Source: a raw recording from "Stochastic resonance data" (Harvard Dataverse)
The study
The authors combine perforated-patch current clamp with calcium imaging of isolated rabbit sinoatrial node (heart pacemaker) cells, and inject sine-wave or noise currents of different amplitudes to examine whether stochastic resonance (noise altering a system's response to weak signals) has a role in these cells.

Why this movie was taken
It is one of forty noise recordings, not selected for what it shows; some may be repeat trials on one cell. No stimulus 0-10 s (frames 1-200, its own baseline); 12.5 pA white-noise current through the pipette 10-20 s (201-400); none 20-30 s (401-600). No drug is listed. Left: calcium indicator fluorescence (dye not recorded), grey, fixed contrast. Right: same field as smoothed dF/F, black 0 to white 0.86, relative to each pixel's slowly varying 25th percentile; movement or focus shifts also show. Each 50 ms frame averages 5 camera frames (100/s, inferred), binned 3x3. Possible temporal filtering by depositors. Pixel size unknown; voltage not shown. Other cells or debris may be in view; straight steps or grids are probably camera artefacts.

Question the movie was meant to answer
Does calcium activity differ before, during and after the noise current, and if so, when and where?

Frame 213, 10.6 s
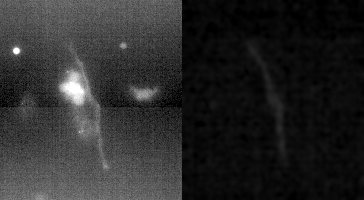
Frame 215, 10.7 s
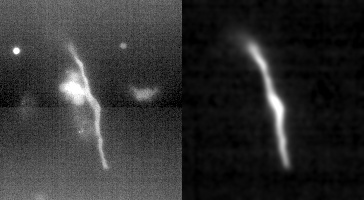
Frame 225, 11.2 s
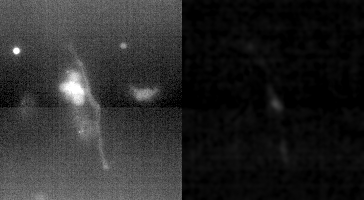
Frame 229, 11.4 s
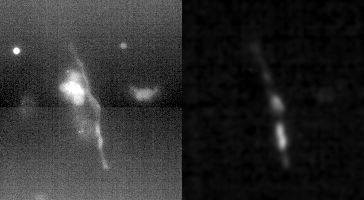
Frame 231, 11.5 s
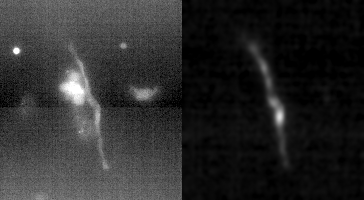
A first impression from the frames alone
A three-site release follows both isolated beats at a similar delay, failing to beat the first time and preceding a beat the second. Seen: after the 10.7 s beat, calcium is released from the lower arm, bend and upper tip at about 11.2-11.4 s. It spreads as converging waves and no synchronised beat follows. After the 18.7 s beat, which also followed a long quiet, my notes place foci in the same three regions at about 19.3 s, and the whole strand then fills at 19.4 s. Both responses come roughly 0.6 s after the beat. Inference: each beat may reload the store and start a stereotyped delayed release, so what differs is whether the membrane answers it. This is a within-cell matched pair, one failure and one success, both under noise. It would make beat-to-release-to-beat re-excitation the step that starts the train. Established: sodium-calcium exchange can turn such release into depolarising current.

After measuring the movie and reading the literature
Same regions release calcium; only once beating follows
About 0.6 s after each of two isolated beats in one heart pacemaker cell, calcium reappeared in the same three regions; the first time it crept along the cell without a beat, and the second time a full beat filled the cell within about a tenth of a second.

The test that would decide this, calcium at full rate against voltage and injected noise, cannot be run on these files. What follows is pattern, with cause inferred.

This cell was quiet for ten seconds, then beat once at 10.65 s under noise and once at 18.62 s after eight more quiet seconds. Both beats lit the strand nearly at once. After 2 of 2, calcium reappeared about 0.6 s later in the lower arm, bend and upper tip, so the first reader's observation stands.

The form differed. First, tip and lower arm began at 11.25 s, the bend later, and the lower focus crept upward at about 150 px/s; at most 56% of the strand was active and no beat came. Second, foci appeared in one 50 ms frame at 19.25 s and the strand was full two frames later. The lower focus lay about 10 px away. Frame averaging could hide a sequence in the second case, but could not make the first case's wave.

The regions are the cell's habitual ones. In 17 of 17 train beats the earliest rise was in one of them (bend 11, lower arm 5, tip 1), though I chose the regions after looking and they cover about half the strand. The lead exceeded one frame in 10 of 17. The crucial 19.29 s beat, at 0.039 s, was not among them, so release before upstroke is unproven there. After the final beat, scattered release in the same regions failed again: 2 of 2 scattered episodes failed. A beat itself synchronises calcium, so this contrast is partly circular.

Noise timing is a live rival. Calcium rises coincide across six recordings during noise (50 against 24.4 expected, p=0.0003, surviving every leave-one-out), suggesting a replayed waveform; but the quiet period is not a clean control (16 against 10.4, p=0.036). Neither release time is shared convincingly: 11.2 s p=0.18, 19.3 s p=0.61. A fixed delay is not supported: later train gaps are 0.41-0.56 s, and first-beat sizes were equal.

No opened movie repeated it: 0 of 22 testable beats in four movies had strong post-beat release, with limited sensitivity.

The biology is known. Failed release escalation precedes missed beats in waking dormant cells (PMC8063038); delayed, synchronising release precedes beats in rabbit cells (PMC3695077); preferred sites are described (PMC5612473). The source paper treats noise-synchronised release before the first beat. What is left is one cell's failure/success pair after isolated beats: a modest new case of a known process.

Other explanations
1. Noise timing; the equal delay is chance (about 20%). Seen: across six movies calcium-rise coincidences within 0.1 s in 10.1-20 s were 50 against 24.4 expected (p=0.0003); every leave-one-out gave p<=0.0007, and without 574 and 603 it was 11 against 4.6, p=0.005. Against: 0-10 s is not clean, 16 against 10.4, p=0.036 (p=0.07 at a slightly narrower window; p=0.002 without 596). Trace correlation: mean r 0.16 during, -0.01 before. Inference: a replayed noise waveform, probably helping to trigger the beats near 10.65 s (matched in 590, 617, 603: 3 of 5, p=0.03) and 18.65 s (617 and a small rise in 589; p=0.19, weak). At about 11.2 s there are small rises in 589, 596, 603 but p=0.18; at 19.3 s 1 of 5, p=0.61. So noise timing of the two local releases is not shown.
2. The 19.3 s foci are just a patchy start of the beat's own transient, from sites recovering unevenly after a recent beat (about 25%, may overlap 1). For: lead 0.039 s, below a frame. Against: later train beats led by up to 0.15 s at the same regions. Needs voltage.
3. Movement or display artefact (<3%). Rises occur in the left panel with fixed F0 and travel. Averaging 5 camera frames into 50 ms, possible temporal filtering and duplicate frames could blur true order, and could make sequential foci look simultaneous in episode 2; they could not create the 0.25 s travelling wave. dF/F smoothing widens foci.

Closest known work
Nearest: PMC8063038 (opened, passages). Guinea-pig dormant cells waking under cAMP: missed ignitions preceded by failed escalation of the release ensemble. Same failure/success contrast; species and trigger differ. Left as new: one rabbit cell under noise with release in the same regions about 0.6 s after two isolated beats, one failing and one followed by a beat.
PMC3695077 (opened, passages): rabbit cells; near-synchronous releases at diverse sites after each transient merge into the next, and period and synchrony relate to cycle length. Regular beating, no noise.
PMC5612473 (opened, passages): mean rabbit release period about 0.30 s, preferred release locations over several cycles. Same favoured sites; the delay here is about twice as long.
PMC13174630 (source, opened in part): synchronised release before the first beat under noise, not post-beat release.
PMC6062622 (not opened, abstract opening): recovery from refractoriness as a possible synchroniser in myocardium.

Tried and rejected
A fixed 0.6 s delay: first-to-second gap 0.67 s, but later train gaps 0.41-0.56 s (16 intervals), and post-last-beat sites fire at about 0.3, 0.5 and 0.75 s.
Different loading read from first-beat size: 0.92 against 0.89, no difference.
A shared noise push at 19.3 s: not found (1 of 5, p=0.61). At 11.2 s: not significant (p=0.18).
Clean pre-noise control for shared timing: not clean on the rerun (p=0.036).
Repeat in other cells: 0 of 22 beats in four movies.
Release before the upstroke at 19.3 s: unresolved, lead below one frame.
Full-rate latency, voltage order, noise overlay: not possible here.

